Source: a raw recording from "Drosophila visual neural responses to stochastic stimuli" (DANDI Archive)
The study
The authors alter ion channel expression, or block synaptic output, in single cell types of the fly's motion-detection circuit, and ask how the timing of excitatory and inhibitory inputs bears on the speed tuning of the direction-selective T4 (light edges) and T5 (dark edges) neurons.

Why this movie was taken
It is one recording of many, collected to compare T4/T5 responses between manipulated and control flies. Going by its label (T4T5_GC6f_Mi4), this female is a genetic control: Mi4 driver, no manipulation. Two-photon imaging (930 nm) of the optic lobe in the living fly; T4 and T5 express GCaMP6f, brighter as calcium rises. Left: fluorescence, fixed contrast. Right: dF/F against each pixel's 25th percentile in this clip, -40.7% (black) to +456.1% (white), dim pixels damped. The clip is the first 780 of 12762 raw frames, 4 averaged per frame (about 0.31 s each at the stated 13 Hz; the series header says 3 Hz, taken to be an error), 0 to 59.69 s. Visual stimuli were used, but their type and times here are not stored. Horizontal stripes or uniform flicker are probably stray stimulus light. Frames appear already motion-corrected, which can leave black margins and jumps; bleaching is uncorrected. Scale and orientation unknown; individual structures are unlabelled.
Question for this movie: does fluorescence in the T4/T5 field change during the clip and, if so, where, when and for how long?

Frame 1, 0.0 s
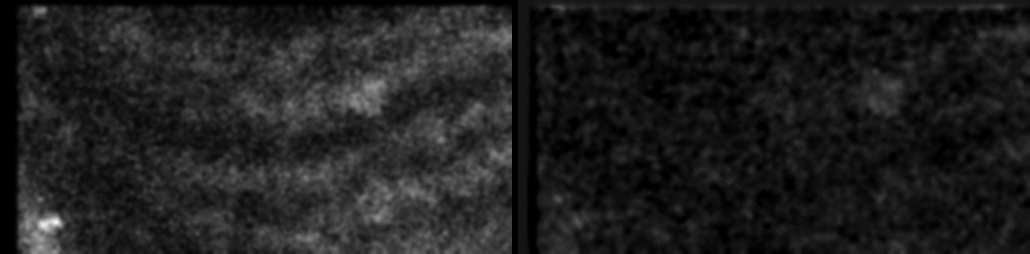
T4 and T5 neurons are the fly's first strongly direction-selective motion detectors. In other work, T4 dendrites in the medulla compare signals from neighbouring points in the visual field when light edges move, and T5 dendrites in the lobula do so for dark edges. Both send axons to four lobula plate layers, one per preferred direction, so motion should raise calcium in some layers more than others. Mi4 is a GABAergic input to T4, thought to supply delayed inhibition that helps set direction and speed tuning. This fly carries the Mi4 driver without a manipulation, so Mi4 inhibition should be intact and its responses serve as a reference.

GCaMP6f outlines curved bands of neuropil separated by dimmer gaps, probably lobula plate layers filled with T4/T5 terminals, although the bands are unlabelled. The population is near its resting calcium level, since dF/F is low almost everywhere. One patch of terminals in a band is modestly above baseline, and it is also bright in raw fluorescence, which could be local activity or a response already fading. The very bright spot at the field's edge has little dF/F, so it more likely reflects dense expression or high resting fluorescence than a calcium rise.

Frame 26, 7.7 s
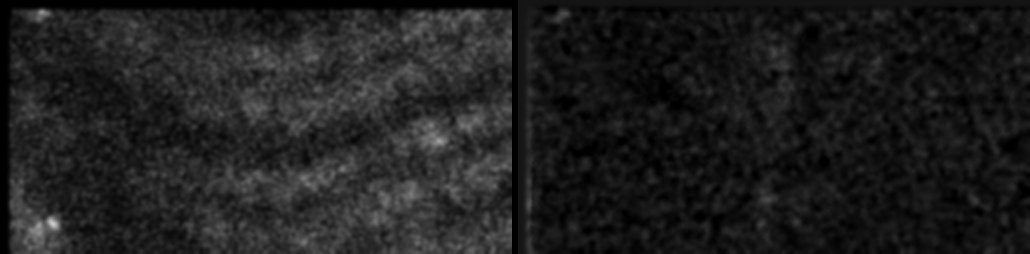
The T4/T5 population stays close to rest, with brief calcium rises confined to small groups of processes. The patch raised at the start is joined at 0.3 s by a row of processes farther along its band, then fades to about a third by 1.2 s and to baseline by about 2 s, which supports a short local response already under way. Two compact spots near the field's edge flash at 0.6 to 0.9 s. In the deepest band, a rounded cluster flares at 2.5 s in both raw fluorescence and dF/F, keeps about a third of that by 2.8 s and is gone by 4.3 s. GCaMP6f typically decays over a fraction of a second to about a second, so each probably reports one short bout of calcium entry.

After that first half second, no band brightens along its length, as might be expected if wide-field motion drove one direction layer. The earliest rises coincide with a small uniform step in stray light, so they may answer a change on the screen; the later flickers have no such partner and could be spontaneous. One bright terminal cluster persists with little dF/F, so it mostly reflects high baseline fluorescence. The faint dF/F at 7.7 s is too close to noise to call.

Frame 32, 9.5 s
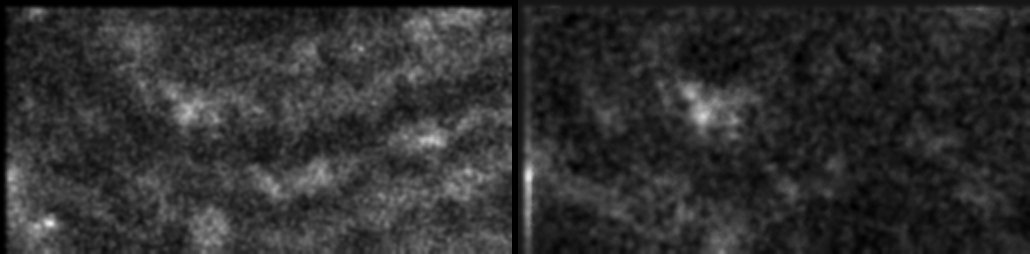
A group of T4/T5 processes at one end of a band is taking in calcium, and the rise is stronger and longer than the earlier ones. It begins faintly at 8.3 s, is clear in both raw fluorescence and dF/F by 8.6 s, and is brightest and broadest at 9.5 s, with no decay yet. A climb lasting over a second suggests repeated or sustained input, since a single brief calcium entry would normally peak sooner in GCaMP6f. The active zone widens to neighbouring processes, perhaps as adjacent columns join.

From about 8 s a uniform signal also rises, by the same absolute amount in bright bands and dim gaps, so it is stray stimulus light rather than calcium. Other flies of the study show the same rise at the same time, which ties this bout to a brightening screen. In other work T4 answers moving light edges, so T4 is the likelier source. Across the dim gap, the rounded cluster climbs steadily from 8.9 s to 9.5 s, more like a second calcium response than a sudden depth shift; a small sideways tissue shift accompanies it and may explain the more diffuse patches.

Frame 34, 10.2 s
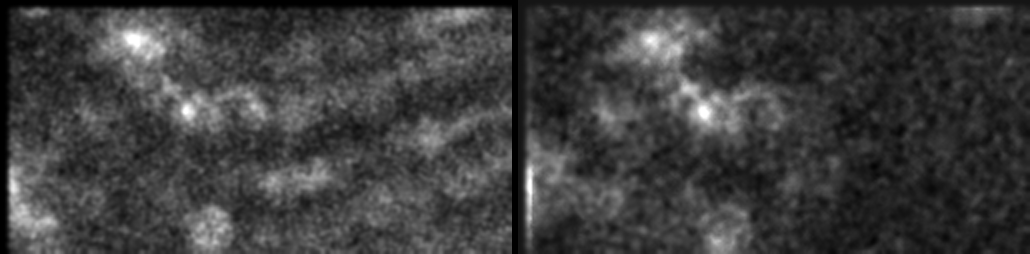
The calcium response is recruiting more T4/T5 processes while the first group stays active. A second group, farther out toward the same end of the neuropil, goes from near baseline at 9.5 s to strongly raised in both raw fluorescence and dF/F at 9.8 s, then widens by 10.2 s. That is a much faster onset than the first group's, which fits synchronous drive. The first group, now active for almost two seconds, sharpens to a bright focus, and a thin arc of processes on its other side lights up at 10.2 s.

Because T4/T5 are retinotopic, a stimulus reaching new columns could recruit groups in turn. Spread to both sides argues against a simple one-way sweep, and separate direction layers could also be involved. Most of the bands away from this end stay near rest, so the response remains local. The rounded cluster across the gap keeps climbing in place, and tissue around the bright edge spot rises with it, so both are probably active too. Stray light is also rising steeply over the whole field, which accounts for the general lift in dF/F.

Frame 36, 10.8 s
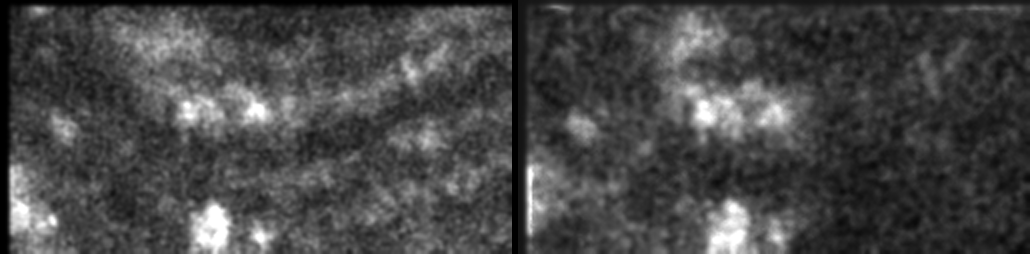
Calcium activity is moving between groups of T4/T5 processes. The outermost processes, which switched on abruptly at 9.8 s, fall to less than half by 10.5 s and to baseline by 10.8 s, about as fast as GCaMP6f would decay once input stops. Their inner neighbours in the same outer group are meanwhile still climbing at 10.8 s, so the activity there is being handed inward rather than simply fading. The first group stays active beyond two seconds, and the adjoining arc strengthens into a second focus, as expected if a stimulus is crossing one column after another.

The rounded cluster across the gap brightens steeply in both raw fluorescence and dF/F while holding its place, and a smaller neighbour joins it by 10.8 s. These are calcium rises in fixed processes, although whether they are terminals or cell bodies is unclear. Another compact patch appears nearer the field's edge at 10.8 s.

Activity in separate bands fits input to more than one direction layer, but most of the remaining neuropil stays near rest, so the response is still regional.

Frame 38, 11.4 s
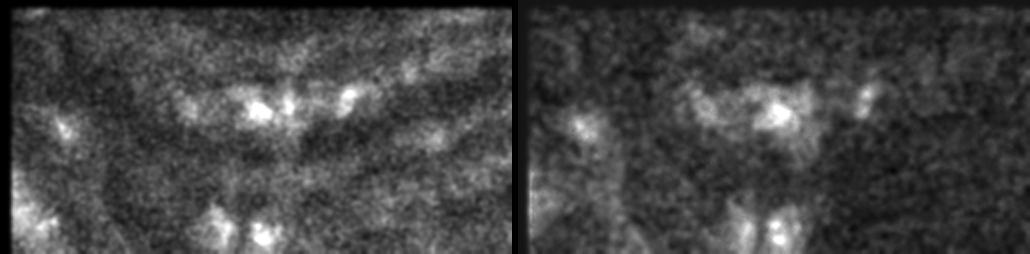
Calcium activity is passing along the T4/T5 terminals in the same direction in two separate bands. In the main band, the first group finally fades after about three seconds, its focus still sharp at 11.1 s but weak by 11.4 s. The neighbouring focus strengthens, and a new compact patch lights up farther along at 11.1 s, with quieter band in between. Across the gap, the rounded cluster dims while its smaller neighbour brightens. The foci hold their places, so this is a handover between groups rather than sliding tissue.

A matched handover in both bands fits a stimulus crossing neighbouring retinotopic columns and driving terminals in more than one layer. I earlier counted spread to both sides against a one-way sweep; since about 10.2 s the activity looks more like one, with the outer group now nearly back to baseline. Separate stimuli in turn remain possible. The patch near the field's edge stays active, while the far part of the bands remains near rest.

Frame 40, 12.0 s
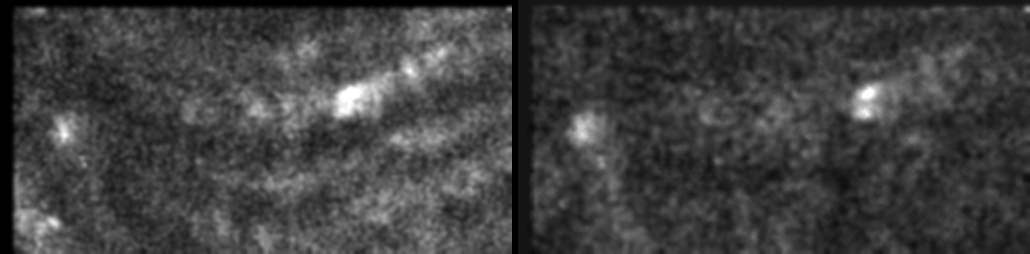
T4/T5 calcium is leaving the central columns and arriving in those farther along the main band, as an inward sweep would require. The central focus and both clusters across the gap fall together, the focus to roughly a third of its peak by 12.0 s and the clusters lower still. A fall this quick fits GCaMP6f decay after calcium entry stops, and its shared timing suggests that both regions lost a common drive.

The farther patch, which appeared at 11.1 s, strengthens and widens over the same interval, and a row of processes beyond it rises clearly by 12.0 s in both raw fluorescence and dF/F. This continues the advance in the main band, so a stimulus is probably reaching further columns. The second band shows at most a weak new group farther along, so the parallel handover I described is less secure there, though a partner could lie outside the field. Stray stimulus light has stopped rising and holds steady over the field, so it cannot explain these opposed changes. The patch near the field's edge stays active, outside this sequence, and may have a separate input.

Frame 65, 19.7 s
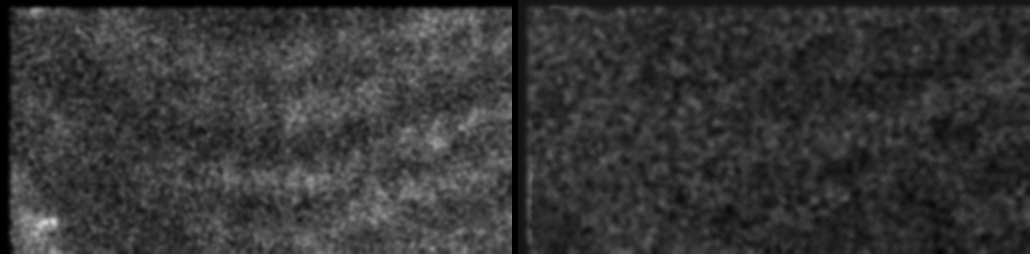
The T4/T5 response completes its inward sweep and the population then returns to rest while the screen probably stays bright. The farther patch of the main band peaks at about 12.6 s, and the row of processes beyond it lights up most strongly at 12.3 s, reaching well toward the far end of the band. Activity has thus travelled from the outer end through the central foci to the far columns in two to three seconds, as expected when an edge crosses neighbouring retinotopic columns. The patch falls to less than half by 13.5 s, then keeps a faint residue, about a fifth of its peak, until about 16.3 s. Clear activity lasted five to six seconds from 8.3 s.

The patch near the field's edge flickers weakly until about 18 s, sometimes with the thin trail seen at 12.0 s, probably renewed calcium in the same processes. The field's median dF/F stays near 60% above each pixel's baseline until about 18 s, then begins to fall, equally in bands and gaps. That is stray stimulus light. The terminals are quiet beneath it, which fits cells driven by moving edges rather than by steady light.

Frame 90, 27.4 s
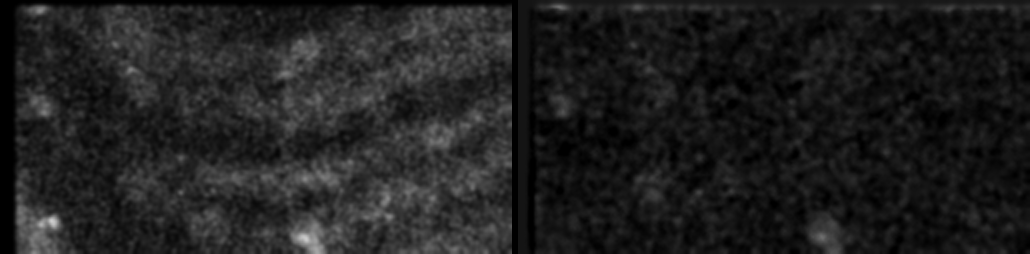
A second bout of calcium activity passes inward along T4/T5 processes of the outermost band after the quiet period. At 22.2 s a slender, oblique streak is active at its outer end, perhaps an axon bundle or a narrow row of terminals. By 23.4 s it has dimmed and a broader, stronger cluster farther along is active, and the innermost part peaks at about 24.0 s, together with weaker patches in a deeper band. This fits an edge crossing neighbouring columns and driving more than one layer. From about 24.9 s the outer end brightens again at roughly half its earlier strength, against that order, and fades by 27.4 s. A separate group in the deepest band flashes at 26.2 s and is gone by 27.4 s, leaving its neighbour as the main focus.

The whole-field background falls throughout, equally in bands and gaps, and does so at about the same time in other flies, so it is stray light from a darkening screen. The processes active now are mostly not those of the first bout, which came as the screen brightened. In other work T5 responds to moving dark edges (PMC5582866), so T5 terminals are the likelier source here.

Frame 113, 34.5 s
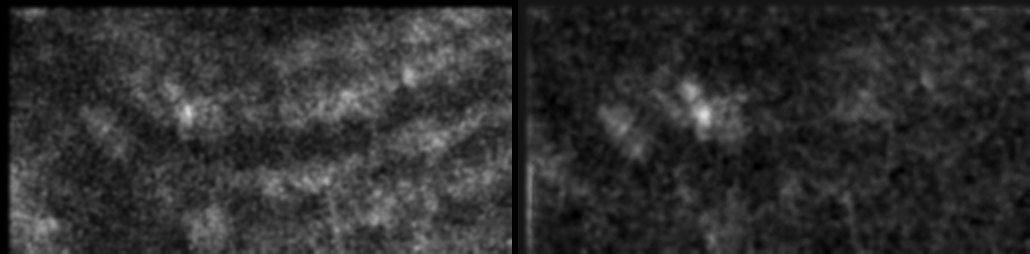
A third bout of T4/T5 calcium activity begins as the screen brightens again. Before it, only small groups are active: a compact focus near the field's edge flickers at 27.1 to 30.2 s and a neighbouring patch outlasts it weakly, while a faint group in the outermost band appears near 29 s. The deep-band focus left at 27.4 s is gone by 28.6 s.

By 32.9 to 33.2 s, two separate groups have switched on: a short chain of processes at one end of the main band, and a patch in a deeper band well away from it. Stray light starts to rise over the whole field at the same time, so a shared visual drive is likely. By 34.2 s the distant patch has faded, while the chain has strengthened in both raw fluorescence and dF/F, and an elongated group beyond the dim gap joins it by 34.5 s. Drive to this end is therefore sustained or renewed, perhaps reaching neighbouring columns or another layer.

The far part of the main band also climbs from 33.8 s to more than double by 34.5 s. A small tissue shift accompanies this, but so steady and local a rise is more likely calcium.

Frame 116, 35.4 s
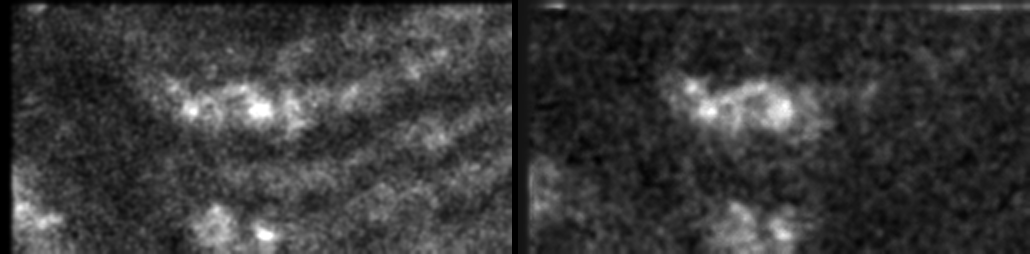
The third bout becomes a broad calcium response as T4/T5 processes are recruited along the main band from its far part toward the active end. The far focus peaks at 34.8 s; the stretch between it and the chain rises at 35.1 s; by 35.4 s a strong focus next to the chain has formed as the far focus declines. This reverses the order of the first bout, so an edge is probably crossing the same columns the other way, while the chain, active since about 33 s, has its own earlier drive. The elongated group beyond the gap decays by 35.1 s, so it is driven separately.

Across the gap, the rounded cluster and its smaller neighbour go from weak to bright in both raw fluorescence and dF/F, the same pair active at 10.8 to 11.4 s. This repeated pairing, again while stray light shows the screen brightening, suggests that both regions share a recurring visual input. A small tissue shift cannot easily explain such steep, selective rises.

Strong responses of the same foci in both orders are unexpected for terminals of a single direction layer. Several subtypes may overlap here, or the two edges may have differed in other ways.

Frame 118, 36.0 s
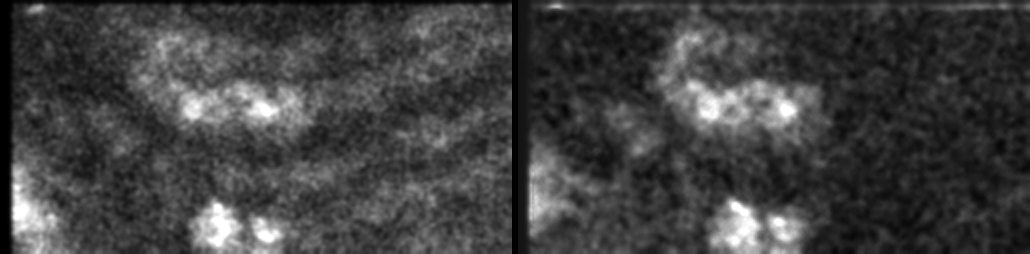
The third bout is still recruiting T4/T5 processes, now mainly outward from the active end of the main band. The foci in that band and the paired clusters across the gap climb together to 35.7 s, then level off by 36.0 s, with the larger cluster still filling in. This shared time course strengthens the case for common drive to both regions.

By 36.0 s, a curved row of processes, barely raised at 35.7 s, connects the end of the chain to the outer neuropil. Weaker patches appear in the formerly quiet tissue toward the field's edge, and the edge group also rises. The arc could be axons or terminals of neighbouring columns, perhaps reached as a stimulus moves or expands. The brief focus farther along the main band has gone, and the far bands remain near rest, so the response is broad but regional. A depth shift could contribute to the diffuse patches, but less easily to the arc, which is clear in both raw fluorescence and dF/F.

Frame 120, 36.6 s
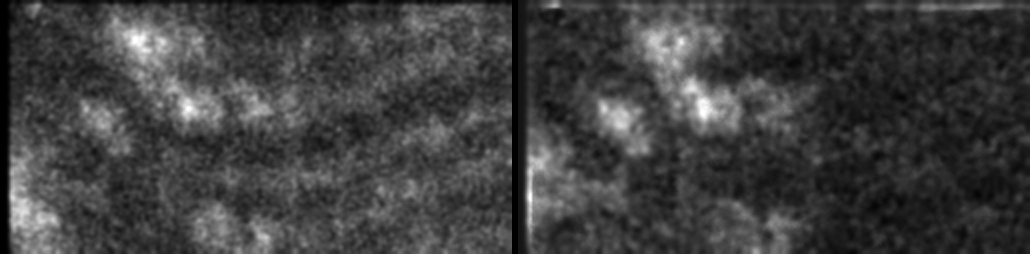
Calcium activity is being handed outward, toward the end of the neuropil, as T4/T5 processes recruited earlier in this bout switch off. The paired clusters across the gap weaken by 36.3 s and are below half of their peak by 36.6 s, and the inner focus of the main band fades with them. That matches their joint shutdown at 11.4 to 12.0 s, supporting an input shared by both regions that has now stopped.

The focus at the end of the chain stays active, and the outer part of the arc builds into a strong patch. A separate group between the arc and the field's edge, faint at 36.0 s, becomes a distinct cluster by 36.3 s and strengthens. A small tissue shift cannot easily explain such opposed changes.

From the far focus at 34.8 s to the outer arc now, activity has crossed the main band in the opposite order to the first bout, and the same foci were strong both times. A light edge moving back across the same columns would explain the order. Terminals of one direction layer should not respond strongly to both directions, however, so different subtypes may be mixed in this band, or successive local stimuli may have acted instead.

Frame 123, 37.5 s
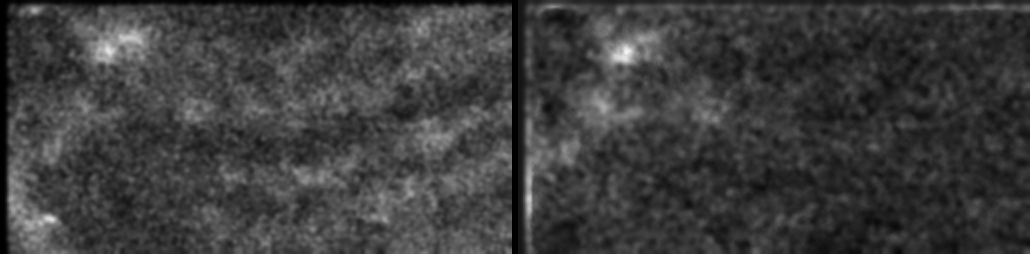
The third bout is ending, with T4/T5 activity retreating to the outermost end of the neuropil as one last small group is recruited. The paired clusters across the gap are near baseline by 36.9 s. The focus at the end of the chain stays put but fades to a faint trace by 37.5 s, and the separate group nearer the field's edge breaks up and dims with it. Losses over about 0.6 to 0.9 s fit GCaMP6f decay after calcium entry stops.

In the outer arc, processes just beyond the existing patch rise weakly at 36.9 s and become the strongest focus by 37.2 s in both raw fluorescence and dF/F. They remain active at 37.5 s as their inner neighbours fade. Because the chain focus holds its position meanwhile, this is a handover rather than sliding tissue. It extends the outward order, as expected if a stimulus is reaching further retinotopic columns, though separate local inputs in turn remain possible. The far bands stay quiet.

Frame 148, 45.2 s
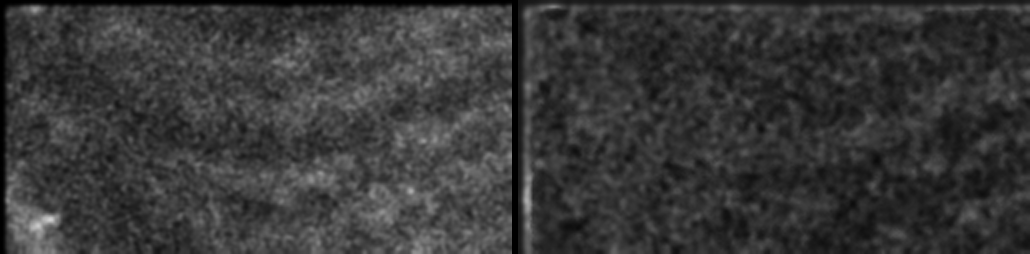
The T4/T5 population falls silent, ending the third bout after about five seconds, about as long as the first. The outermost processes, still strongly active at 37.5 s, are near baseline by 38.2 s along with their fading neighbours, and no later group takes over. That decline is quick enough for calcium entry to have stopped soon after 37.5 s, so the outward handover ends at this group, or continues in columns outside the field.

The terminals then stay quiet for at least six seconds, apart from weak flicker near the field's edge. The whole field nevertheless remains about 50% above its dF/F baseline, equally in bands and gaps, because steady stray light shows that the screen has stayed bright. T4/T5 responded while the light was rising and not while it was constant, as expected of cells that report moving edges; in other work control T4 and T5 hardly respond even to full-field flashes (PMC13211874). Spontaneous firing would not be expected to follow the light in this way. The faint band-shaped dF/F at 45.2 s, in the far neuropil, is too weak to separate from a small depth shift.

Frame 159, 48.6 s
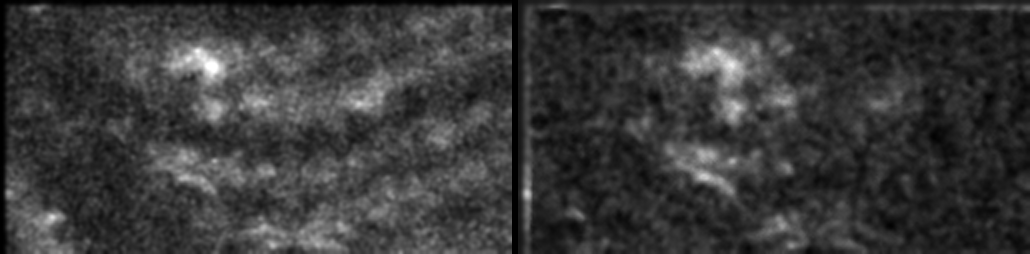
T4/T5 processes begin a fourth bout of calcium activity after nearly ten seconds of near silence, now as the screen darkens. Stray light has been easing since about 45.5 s. A weak rise in the far part of the main band from about 47.4 s comes first, and by 48.0 s small groups switch on in three bands at roughly the same position along them. This aligned onset fits columns receiving one visual event and passing it to terminals in several layers, although layer identity is unconfirmed.

By 48.6 s, the response is stronger and broader in both raw fluorescence and dF/F. In two bands it extends outward, toward the side of the bright edge spot: a large cluster with a rounded focus beside it appears in one, and slender, streak-like processes replace a fading compact spot in the other. The third band's group stays nearby but spreads. A stimulus moving into neighbouring columns could do this.

Bouts one and three began as stray light rose, and the second and this one came as it fell. The active processes also resemble those of the second bout, so light edges and dark edges probably alternate, driving mainly T4 and then mainly T5.

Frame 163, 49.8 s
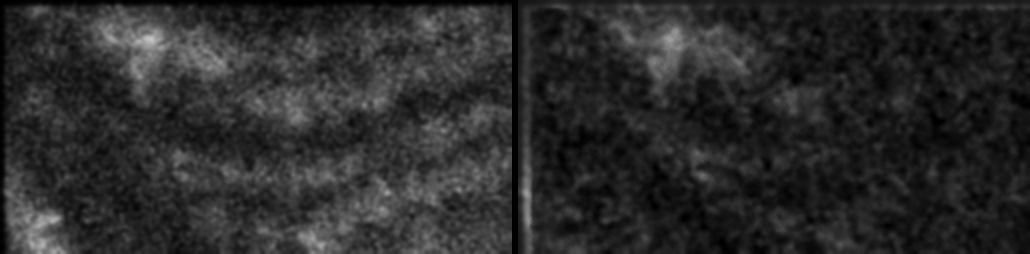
The fourth bout peaks and then shuts down band by band, leaving T4/T5 processes at the outer end of the neuropil active longest. The large cluster and the group in the next band strengthen by 48.9 s and stay strong at 49.2 s, while the third band's group is already fading. The rounded focus beside the large cluster weakens by 49.2 s and is lost by 49.5 s. The next band's group then falls quickly, leaving only a trace at 49.8 s, which fits GCaMP6f decay once calcium entry stops.

Meanwhile, a new focus appears farther out at 48.9 s and widens. It remains at 49.8 s, in both raw fluorescence and dF/F, as the large cluster fades. This outward handover has the same direction as in the third bout and fits an edge reaching further columns. An isolated spot beyond it flares at 49.2 s and is gone by 49.8 s, probably a brief response in a few processes. Stray light falls most steeply over this interval, so the screen is darkening while these processes respond, which points to dark edges and T5. The fall also lowers dF/F everywhere, but the handover remains once that uniform loss is allowed for.

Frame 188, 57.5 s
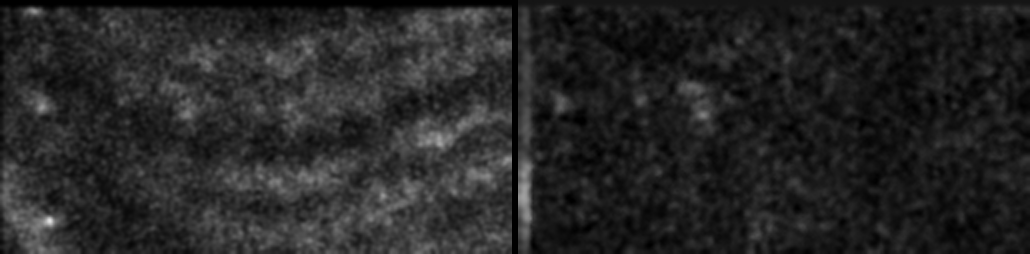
The fourth bout ends about four seconds after it began, and T4/T5 activity contracts to small, weak groups before new processes switch on. The outward handover runs on to the outermost processes, which peak at about 50.2 s and are down to half by 51.1 s. A compact patch in a deep band is active at 51.1 to 51.4 s and gone by 52.3 s. The same patch flashed at 26.2 s, also late in a darkening bout, so it probably receives a recurring late input rather than an unrelated one. A thin streak at the outer end lingers until about 52.6 s.

From 53.8 to 57.8 s two small patches near the field's edge flicker, as they did at 27 to 30 s after the earlier darkening. They hold their places, so this is repeated activity in the same processes rather than a moving front.

By 57.2 to 57.5 s, two adjoining foci near the active end of the main band rise in both raw fluorescence and dF/F just as stray light begins to climb. This opens a fifth bout about 24 s after the third began, close to the interval between the first and third, so a repeating light-edge stimulus is likely.

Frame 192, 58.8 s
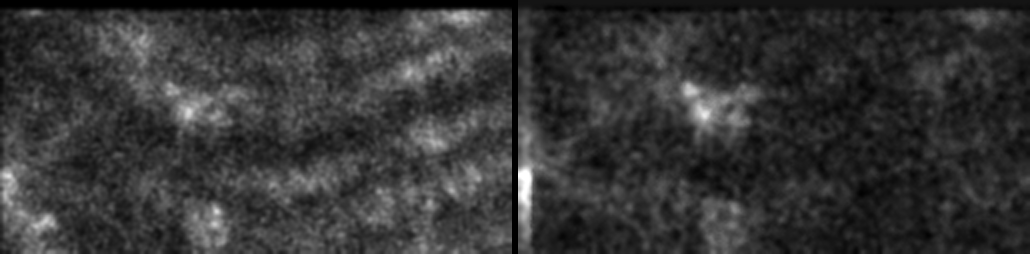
The T4/T5 population enters a fifth bout, in which calcium keeps rising at the active end of the main band as stray light shows the screen brightening. The two adjoining foci are stronger by 57.8 s, and the inner one then intensifies sharply from 58.2 to 58.8 s in both raw fluorescence and dF/F. A climb of well over a second points to sustained or repeated input, as in the first bout. Processes farther along the band, faint at 57.8 s, join as a weaker branch by 58.8 s, probably neighbouring columns.

Across the gap, a rounded cluster appears clearly at 58.8 s, where the paired clusters lit up in the first and third bouts. It follows the main band by about a second and a half, within the one to two seconds seen in those bouts, so the delay belongs to the repeating sequence and may be the time a stimulus needs to reach its columns. The small spot near the field's edge is lost by 58.2 s. The outer group that lit up at 9.8 s also begins to rise at 58.8 s and is probably active again; the faint rise in far tissue could still owe something to a tissue shift.

